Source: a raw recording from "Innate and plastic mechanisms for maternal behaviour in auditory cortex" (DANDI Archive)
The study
The authors image calcium in excitatory or inhibitory neurons of the auditory cortex of female mice while playing pure tones, recorded pup distress calls, or calls morphed to be faster or slower. They ask how much of the cortex's sensitivity to pup calls is innate, and how experience with pups and oxytocin shape it.

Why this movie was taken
It is one recording of many, made to collect responses of excitatory neurons to pure tones in half-octave steps. The mouse is a C57BL/6 female whose pup experience is not described. In vivo two-photon imaging of a calcium indicator (not named); a cell brightens as calcium rises with firing. One grey panel. Sound times are not stored, so changes cannot be matched to tones. The excerpt is raw frames 101-334 of 910, at about 3.9 frames per second, 0 to 59.14 s on the clip's clock. A 3-frame running mean (0.8 s) and slight smoothing blur fast or fine changes. Contrast is fixed; motion and bleaching are not corrected. Scale is not recorded; the view may be rotated or mirrored. The clip was not chosen for its content and may be uneventful.

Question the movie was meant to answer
Do excitatory neurons in this field change brightness while tones are played, and if so which cells, when and how strongly?

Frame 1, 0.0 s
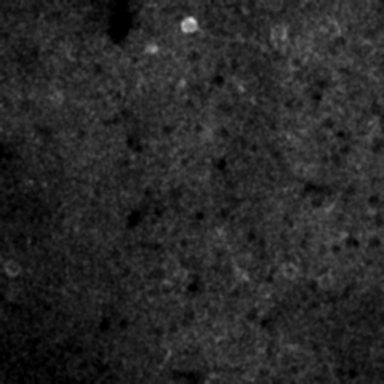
Most excitatory neurons in this patch of auditory cortex are near resting calcium, as expected of a cortex that fires sparsely between effective stimuli. Sound reaches these cells through thalamic input and is shaped by recurrent excitation and local inhibition. When a neuron spikes, voltage-gated channels admit calcium, which the indicator reports as a rise lasting longer than the spikes themselves. In other work, neighbouring cells in mouse auditory cortex often prefer different tones, so responses here may be scattered rather than grouped.

The dim, grainy background is probably neuropil, the mesh of labelled dendrites and axons. A few somata stand out as faint rings because the indicator fills their cytoplasm and is largely kept out of the nucleus. One cell near the large dark gap, probably a blood vessel, is far brighter and filled almost throughout. It could be firing, or it could hold much indicator, including in its nucleus, as overexpressing or unhealthy cells can; a single frame cannot say. The small dark holes are probably unlabelled cells, nuclei of dim neurons or capillaries cut across. The recording will test which neurons brighten above this baseline, though without sound times no rise can be assigned to a tone.

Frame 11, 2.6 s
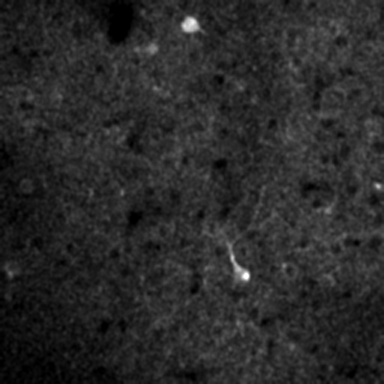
Three excitatory neurons fire at different times while most neighbours stay near baseline, fitting sparse cortical activity. The cell near the vessel brightens sharply, part of its soma at the display limit from about 0.3 to 1.8 s, while its process and several long branches light up; it then fades but stays above its starting level. A fast rise and slow fall is expected when a spike burst admits calcium that is then pumped out and released from the indicator. So the earlier doubt is partly settled: this cell is active, though it may also hold much indicator. A soma far across the field brightens more weakly at about 0.5-1.0 s and fades within a second, probably after fewer spikes.

Then a pear-shaped, probably pyramidal neuron brightens abruptly between 2.0 and 2.6 s, along with its main dendrite and fine branches. Back-propagating spikes probably opened dendritic calcium channels, though synaptic input could contribute; sampling is too slow to show where calcium rose first. The neuropil brightens at the same time, most clearly around this neuron, so neighbouring processes were probably active too. The tissue may also move slightly, but that cannot explain so large a rise. Neither response can be tied to a tone.

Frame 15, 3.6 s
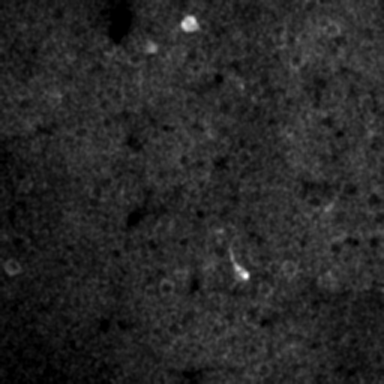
The pear-shaped neuron is now recovering from its burst: calcium peaks at about 2.8 s, then the soma loses half its signal in about a second. The main dendrite loses half in about 0.6 s, and the fine branches, clear until 2.8 s, are lost by 3.6 s. With no further strong firing, pumps and exchangers would clear the calcium, and thin dendrites usually clear it faster than a soma because they have more membrane per volume.

Rings and dark holes elsewhere change no more than usual over this second, so the order is reasonable evidence of faster dendritic clearance rather than of a moving focal plane. It is still not a clean measurement, because the brightest part of the soma briefly reached the display limit and dim branches sink into the background sooner. The neuropil that flared with the neuron falls back over the same second, which suggests that other processes here were active together and then quietened. The vessel-side cell keeps decaying and its thin process fades with it. No new neuron convincingly fires.

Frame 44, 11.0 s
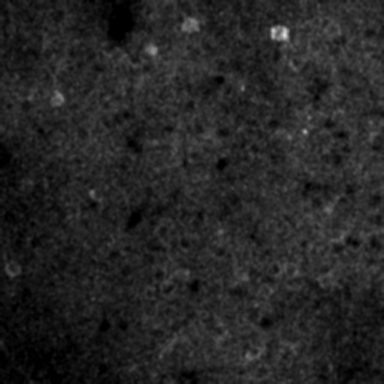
Activity passes to a different excitatory neuron while the first active cells quieten, so firing in this patch is sparse and staggered. The pear-shaped neuron has lost most of its signal by 5.1 s, brightens again to peaks near 5.9 and 6.7 s, then declines to near background by 9.7 s. A second and probably a third burst renewed its calcium before clearance finished. The vessel-side cell also rises slightly near 6.5 s, then continues to dim, so much of its earlier brightness was activity.

A ring-shaped neuron, beyond the vessel-side cell from the vessel, is not visible at 8.4 s. It emerges at 9.5 s, peaks at about 10.2 s with a process extending from its soma, and has lost about two-fifths of that signal by 11.0 s. The fast rise, orderly decay and dark nucleus fit fresh spiking in a cell with normally distributed indicator. A pyramidal neuron across the field brightens more weakly about a third of a second later, peaking near 10.7 s. The neuropil across the patch rises at the same time, so these cells probably share an input, although it cannot be assigned to a tone.

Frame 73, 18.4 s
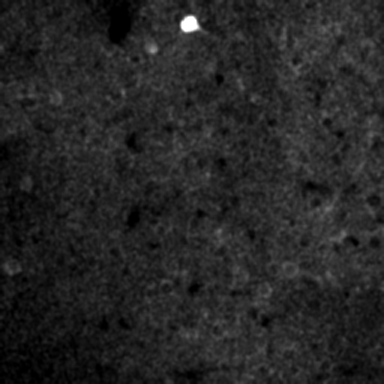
The vessel-side neuron now fires strongly and probably repeatedly, about a second after the ring-shaped neuron fires again. The ring-shaped cell's first transient decays smoothly to background by about 13 s. A second burst lifts it from 14.5 s to a peak at 15.1 s, with its process visible, and it decays again over two seconds. The two bursts rise and fall alike, about 5 s apart, so this is real firing; any small tissue movement near 15 s cannot account for it. Neuropil rises with the second burst too, and the pyramidal neuron across the field brightens weakly near 16 s.

The vessel-side neuron stays dim until 15.6 s, brightens with its thin process by 15.9 s and reaches the display limit by 16.1 s. Long branches light up by 16.4 s, probably as back-propagating spikes open dendritic calcium channels, then fade first. The soma is still at the limit in places at 18.4 s, so its peak and early decay cannot be read. A darker centre at 15.9 s weakens the early suspicion of indicator in the nucleus. Most other neurons show no convincing activity.

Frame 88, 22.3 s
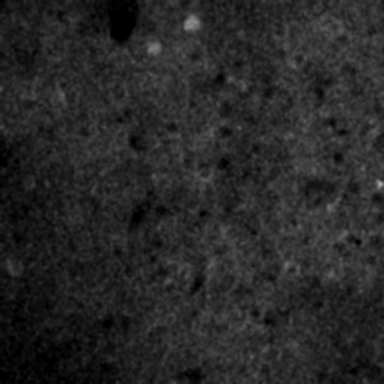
The vessel-side neuron has largely stopped firing and is recovering its resting calcium. Its soma remains at the display limit at 18.9 s, is just below it in places by 19.7 s, then dims steadily to a modest glow at 22.3 s, with no obvious rebound. This decline over more than two seconds fits calcium extrusion and slow release from the indicator after a long burst; occasional spikes could be prolonging it. Its process fades by 19.7 s and is lost by 20.5 s, but rings and dark holes elsewhere shift then too, so this is not clean evidence of faster dendritic clearance.

The dimmer soma between it and the vessel is slightly brighter at 22.3 s, which could be weak firing or better focus. Small bright spots appear briefly at 18.9 s and, at the field edge, at 22.3 s; they may be active dendrites or cells crossing the focal plane. No other neuron convincingly takes over, so activity remains sparse.

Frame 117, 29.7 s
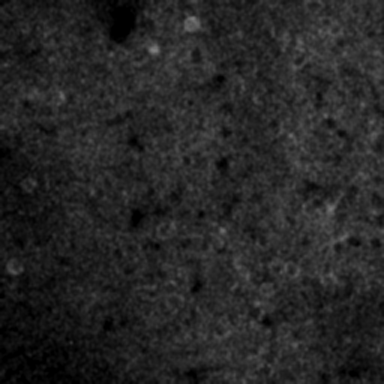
The patch is in a quieter stretch: no excitatory neuron fires a strong burst for about seven seconds, but the tissue is not silent. The neuropil brightens briefly several times, most clearly near 26.9 and 28.8 s, by about 6-8 per cent, which probably reports activity in many fine processes without strong output from the somata here. The far-side soma that flashed near the start brightens weakly at 23.8 s and fades within a second, so it may have fired a few spikes.

The vessel-side neuron stays modestly bright through 24.8 s, is dimmer by 26.1 s, then changes little. That pause before the last decline may mean a few spikes kept topping up its calcium. With calcium low, its rim is slightly brighter than its centre, which again argues against heavy nuclear filling. The smaller soma beside the vessel shows no lasting rise and decay, so its slight brightening at 22.3 s was probably recovery from the tissue shift rather than firing.

A faint pyramidal-looking cell and its process become somewhat clearer from 26.1 s as the tissue drifts back, so focus is the likelier cause. If tones played here, they drove no strong visible somatic response.

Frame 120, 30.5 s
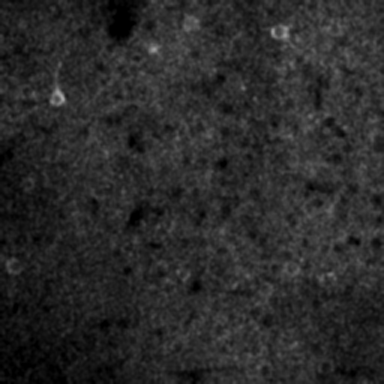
The quiet stretch ends as two well-separated excitatory neurons brighten within about half a second, probably from spike-driven calcium entry. The ring-shaped neuron, last active at 15.1 s, emerges by 30.0 s and peaks near 30.5 s at roughly a third of its first response. The pyramidal neuron across the field, which had brightened weakly after the ring-shaped cell before, is only a faint patch until 30.2 s; then its soma and main dendrite light up together at 30.5 s. Both keep dark nuclei, as expected of cytoplasmic indicator.

The neuropil rises by about 8 per cent at the same moment, so a shared input is more plausible than chance. The timing fits too: the ring-shaped neuron's earlier bursts began about 5 s apart, and this one begins about 15 s after the second, close to three such intervals. A stimulus repeated at a fixed interval could do that, but the sound times are missing and a slow network rhythm could as well. Dark holes and resting rings elsewhere change little, so movement is unlikely to produce these rises. Most neighbours stay near baseline.

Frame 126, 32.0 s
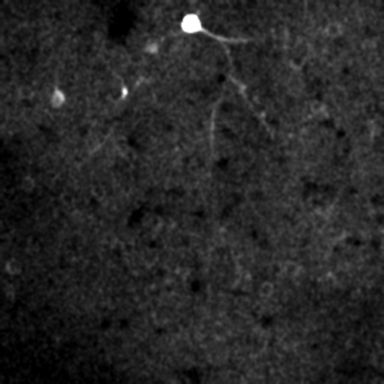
The vessel-side neuron fires strongly again, and calcium rises through its branching dendrites. Its soma is modest at 31.2 s, a bright ring at 31.5 s and at the display limit by 31.7 s; the running mean may have stretched an even sharper onset. The dark centre at 31.5 s again argues against heavy nuclear filling. A process and its long branches emerge with the soma and strengthen through 32.0 s, most carrying about twice the signal they had near 16 s, probably as back-propagating spikes open dendritic calcium channels. The clipped soma cannot itself be ranked. The burst begins about 1.5 s after the ring-shaped neuron's, much as the last one began about a second after it, so late or relayed drive to this cell is possible.

The pyramidal neuron across the field brightens until about 31.0-31.2 s, then its soma dims and its dendrite fades, supporting real firing. The ring-shaped neuron falls to a third of its peak by 31.7 s, at about the pace of its earlier decays. Between the two most active cells, a small bright body with a thin process appears at 31.7 s and strengthens; it could be a neuron clipped by the plane or an active dendrite. Most neighbours remain quiet.

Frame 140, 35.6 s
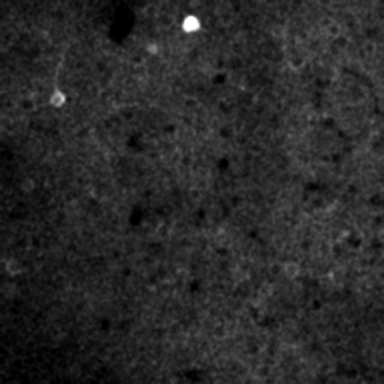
The vessel-side neuron keeps a large somatic calcium load while its dendrites lose their signal. The long branches peak near 32.0 s, lose half their signal within about 0.5-0.7 s and are almost lost by 33.3 s; the thick proximal process shortens to a stub by 34.3 s. The soma stays widely at the display limit until about 34 s, then its edges begin to come off it. Resting rings and dark holes keep their appearance, so this is good evidence of real dendritic decay. Thin branches probably clear calcium faster, but they also start dimmer, and the clipped soma hides its own decay and any further spikes.

The small bright body fades by 33.3 s and vanishes by about 34 s, a brief transient consistent with an active dendrite or a clipped cell. The pyramidal neuron across the field declines steadily to 35.1 s, then brightens abruptly with its main dendrite at 35.6 s. This is a new burst, about 5 s after its last, while the ring-shaped neuron hardly responds. The neuropil rises by about 7 per cent with it, so the patch again receives input at the same interval, now driving a different mix of cells.

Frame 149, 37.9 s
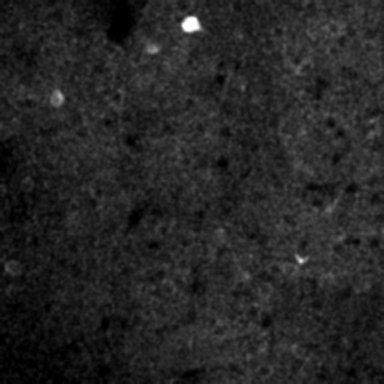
Two neurons fire again in this interval. The pyramidal neuron across the field completes the burst that began at 35.6 s, its soma peaking at about 36.1 s. A thin process on the soma's other side, probably a basal dendrite, also shows at 35.8 s. The main dendrite is a stub by 36.4 s and almost gone by 36.9 s, while the soma dims gradually to 37.9 s. Its dark nucleus fills in during the decay, as it did after its burst near 31 s. That recurrence suggests a delayed nuclear calcium signal more than a change of plane, although light from above and below the nucleus could contribute. Faint branches crossing the neuropil at 35.8 s resemble ones seen near 31 s, but cannot be assigned to a cell.

The vessel-side neuron does not simply recover. Its soma has almost left the display limit by 36.4-36.9 s, then brightens again from about 37.1 s until half of it is back at the limit at 37.6 s. A fresh burst, rather than continuous firing, probably renewed its calcium. At 37.9 s a small V-shaped structure flares among distant rings; it may be an active dendritic branch point or a clipped soma.

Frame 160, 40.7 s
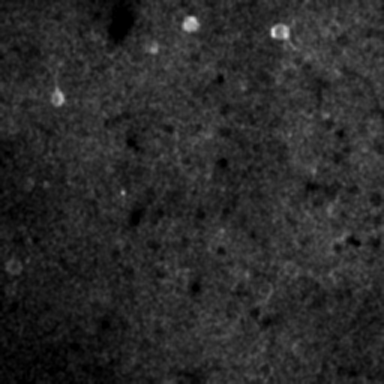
The vessel-side neuron is clearing calcium from its latest burst. Its soma comes off the display limit around 38.9 s and dims steadily to 40.7 s without an obvious rebound, as expected once spiking slows and extrusion outpaces entry.

Two other excitatory neurons then brighten almost together. The ring-shaped neuron beyond the vessel-side cell emerges at 40.2 s and is far brighter at 40.7 s, with a dark nucleus and a thin process. The pyramidal neuron across the field fades until 40.2 s, then its soma and main dendrite light up at 40.7 s, again about a third to half a second behind. The neuropil rises by about 7 per cent with them.

The ring-shaped neuron last fired about ten seconds ago and the pyramidal neuron about five, so both fit a cycle of roughly 5.1 s, with the ring-shaped cell almost silent on the intervening beat. A regularly repeated sound that suits the two cells differently would give this pattern, and so could an internal rhythm. Resting rings and holes barely change, so a returning focal plane is a poor explanation.

The V-shaped structure is gone by 38.9 s, a brief event of uncertain origin.

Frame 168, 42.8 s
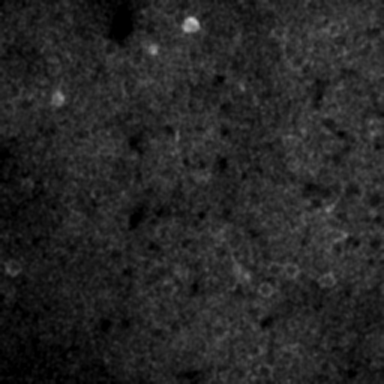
The paired activity is ending, with calcium clearing from both cells at the pace of their earlier transients. The pyramidal neuron's soma peaks at about 41.2 s, then dims gradually to 42.8 s, as expected when spiking slows and calcium is extruded. Its dendrite is faint by 41.7 s and lost by 42.5 s, and its nucleus fills in as before.

The ring-shaped neuron loses half its signal in about 0.8 s after 40.7 s and is near background by 42.5 s. Its earlier bursts also halved in about a second, so this is a real calcium decay rather than a cell leaving the focal plane, and the shared-input reading of the pair holds.

The vessel-side soma stops dimming near 42.2 s and is about 40 per cent brighter by 42.8 s, while the small soma beside the vessel shows no comparable rise. A few new spikes are the likeliest cause, about two seconds after the pair began. Several resting rings seem to sharpen from 42.5 s without a clear transient, so they need not be firing.

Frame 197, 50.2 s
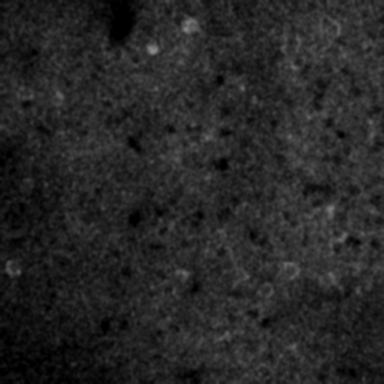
The patch is quieter, but the ring-shaped and pyramidal neurons still fire together once, weakly. The ring-shaped cell emerges at 45.3 s, peaks near 45.8-46.1 s at about half its previous response and halves within a second. The pyramidal neuron, faded to a faint soma by 45.3 s, rises slightly to a peak near 46.1 s. Neuropil brightens by about 5 per cent at the same time. This pairing begins about 5.1 s after the last, so the cycle continues with a smaller response, as a less effective repeat of a stimulus would give.

The vessel-side soma peaks again near 43.0 and 44.5 s, probably from a few spikes, then dims to a modest glow by 50.2 s with one small rise near 46.6 s. These brief renewals help explain why its decline lasts much longer than after its first long burst; a heavier calcium load could also slow it. The small soma beside the vessel does not follow this decline.

The far-side soma seen near 0.8 and 23.8 s flashes again at 46.3-47.1 s and fades within a second, probably real but brief firing. A small bright spot near the far edge at 47.6 s is too brief to interpret.

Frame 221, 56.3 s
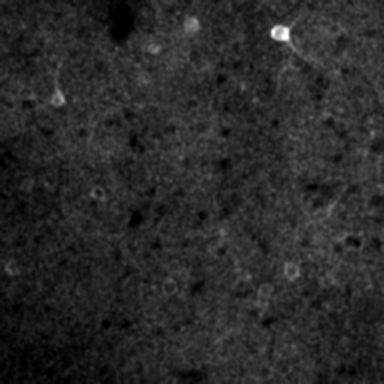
Two well-separated excitatory neurons brighten within the same second, probably because spikes admit calcium, after several seconds with little firing. The vessel-side soma keeps only a modest glow through 55.3 s. The small body that flashed near 32 s brightens again at 54.0-55.3 s, at about a third of its earlier strength. The ring-shaped neuron emerges from 55.3 s and by 56.3 s reaches the display limit, with processes extending from its soma. Its pyramidal partner across the field follows about half a second behind and more weakly, its main dendrite visible and its nucleus dark. A fainter ring-shaped cell nearer the field's middle is starting to brighten too.

This burst begins about ten seconds after the last pairing, two of the roughly 5.1-s intervals; the beat between them, near 51 s, drew no convincing somatic response. Neuropil rises by about 7 per cent now. A repeated stimulus that is effective only on some presentations fits, but cannot be confirmed without sound times. The small vessel-side soma dims around 56 s, so the tissue may have moved slightly, yet other resting structures keep their contrast and the ring-shaped neuron's rise is far too large for that. Animal movement could conceivably alter firing too, but that is a guess.

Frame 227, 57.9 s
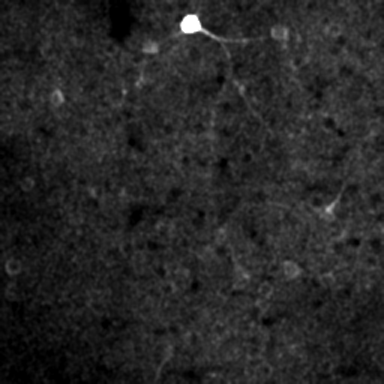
The vessel-side neuron fires another strong burst as the earlier pair recovers. Its soma is modest at 56.8 s, bright by 57.1 s and at the display limit from 57.3 s, hiding any further rise. Branches run toward the ring-shaped neuron, away into neuropil and past the small vessel-side soma, probably as back-propagating spikes admit dendritic calcium. The small body near that last branch brightens weakly with it.

The ring-shaped neuron loses half its signal in about a second, the same pace as its earlier bursts. Its pyramidal partner peaks at about 56.8 s and then dims, its dendrite fading first. A fainter ring-shaped cell nearer the field's middle also peaks near 56.8 s and fades, as it had done weakly with the pyramidal neuron near 31 and 36 s, so a few more cells share this input.

The vessel-side burst begins about 1.4 s after the ring-shaped neuron's, as it did near 16 and 31.5 s, but the pairings near 10 and 45.5 s had no such sequel and that near 40.5 s only a weak one. A late response or network relay is possible, not established. Another pyramidal-looking neuron lights up with its dendrite at 57.6-57.9 s, more than doubling its signal, so firing is likely.

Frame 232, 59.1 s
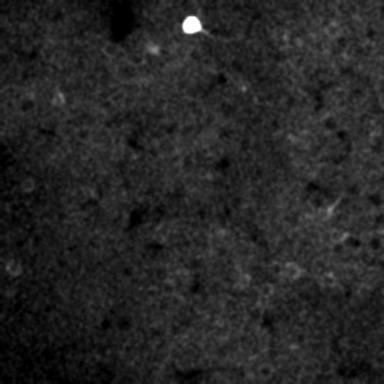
The vessel-side neuron's soma still carries a large calcium load while its dendrites lose their signal. Most of the soma stays at the display limit through 59.1 s, so neither its decay nor further spiking can be read. Its long branches largely vanish by 58.4 s, while the proximal process shortens but remains bright next to the soma. The branches lose half their signal in roughly 0.5-0.7 s, about as fast as after the 32 s burst, and the resting structures show no unusual change. Thin branches therefore probably clear calcium faster in both cases, although they also start dimmer than the soma.

The pyramidal-looking neuron that lit up last peaks at about 58.1 s, then its soma dims gradually while a shortened dendrite remains visible, which supports real firing. The ring-shaped neuron fades toward the background by about 58.9 s, ending its transient. The small body beside the branch near the vessel fades by 58.4 s.

The clip ends with activity still confined to a few neurons, none of it assignable to a particular tone.

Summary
Excitatory neurons in auditory cortex combine thalamic sound input with local excitation and inhibition. Their spikes admit calcium, which pumps and exchangers then clear over seconds. In this patch, activity stays sparse: a few neurons fire strongly while most remain near baseline.

The vessel-side neuron dominates. It bursts at about 0.3, 15.9, 31.5 and 57 s, each time with its dendrites lit, probably through back-propagating spikes, and the dendrites fade before the soma. Smaller renewals near 37 and 43 s help stretch its recovery from the 31.5 s burst to about 50 s. A pear-shaped neuron fires near 2.6 s and again near 5.5-6.7 s. A ring-shaped neuron fires six times, peaking near 10.2, 15.1, 30.5, 40.7, 46 and 56.3 s. A pyramidal neuron across the field usually follows it within about half a second, and also fires near 36 s when the ring-shaped cell hardly responds. These events fall on a cycle of about 5.1 s, and the neuropil brightens on most of the same beats. The tissue shifts noticeably only around 20-22.5 s, so focus does not explain the main transients.

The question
The movie answers much of this. Excitatory neurons do change brightness, and about four do so strongly. The vessel-side neuron is clearest: bright at 0.0 s, at the display limit at 18.4, 32.0 and 59.1 s, and much dimmer at 42.8 s. The ring-shaped neuron's largest responses (10.2 and 56.3 s) are nearly three times its smallest (30.5 and 46 s). The pyramidal neuron responds most at 31.0 and 36.1 s, somewhat less at 41.2 s, about half as much at 56.8 s, and weakly near 10.7, 16.5 and 46 s. Each transient has a fast rise and a decay that halves in about a second, as real firing gives. The display limit still hides the vessel-side peaks. The regular 5.1-s timing fits a sound repeated at a fixed interval. Neuropil in a tone recording from another mouse shows a weaker rhythm of the same period, but a third tone recording does not show it clearly. Without sound times this remains indirect evidence, and no response can be assigned to a particular tone.

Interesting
1. The ring-shaped neuron's onsets fit a 5.1-s cycle closely, yet it skips some beats and varies in strength, and the pyramidal neuron prefers a different subset. Different tones on successive beats could produce this, with moderate confidence; an internal rhythm or arousal cycle is the rival. Compare onsets with sound times, tone identity and silent periods in the full recording.

2. The vessel-side neuron's bursts near 16, 31.5 and 57 s begin about 1.1-1.6 s after the ring-shaped neuron's, but other ring-shaped bursts have no strong sequel. A late response, network relay or intrinsic bursting is possible; responses to tone offset are known in mouse auditory cortex (PMC6610078), but tone duration is not given here. Its prolonged calcium could also reflect abnormal indicator load. Confidence is low. Vary tone duration and use unclipped intensities.

3. The vessel-side neuron's dendrites lost half their signal in about 0.5-0.7 s after both the 31.5 and 57 s bursts, while its soma stayed at the display limit. Faster clearance in thin branches is plausible, with moderate confidence, since the soma is clipped. Image soma and dendrites faster, at lower gain, during evoked spikes.

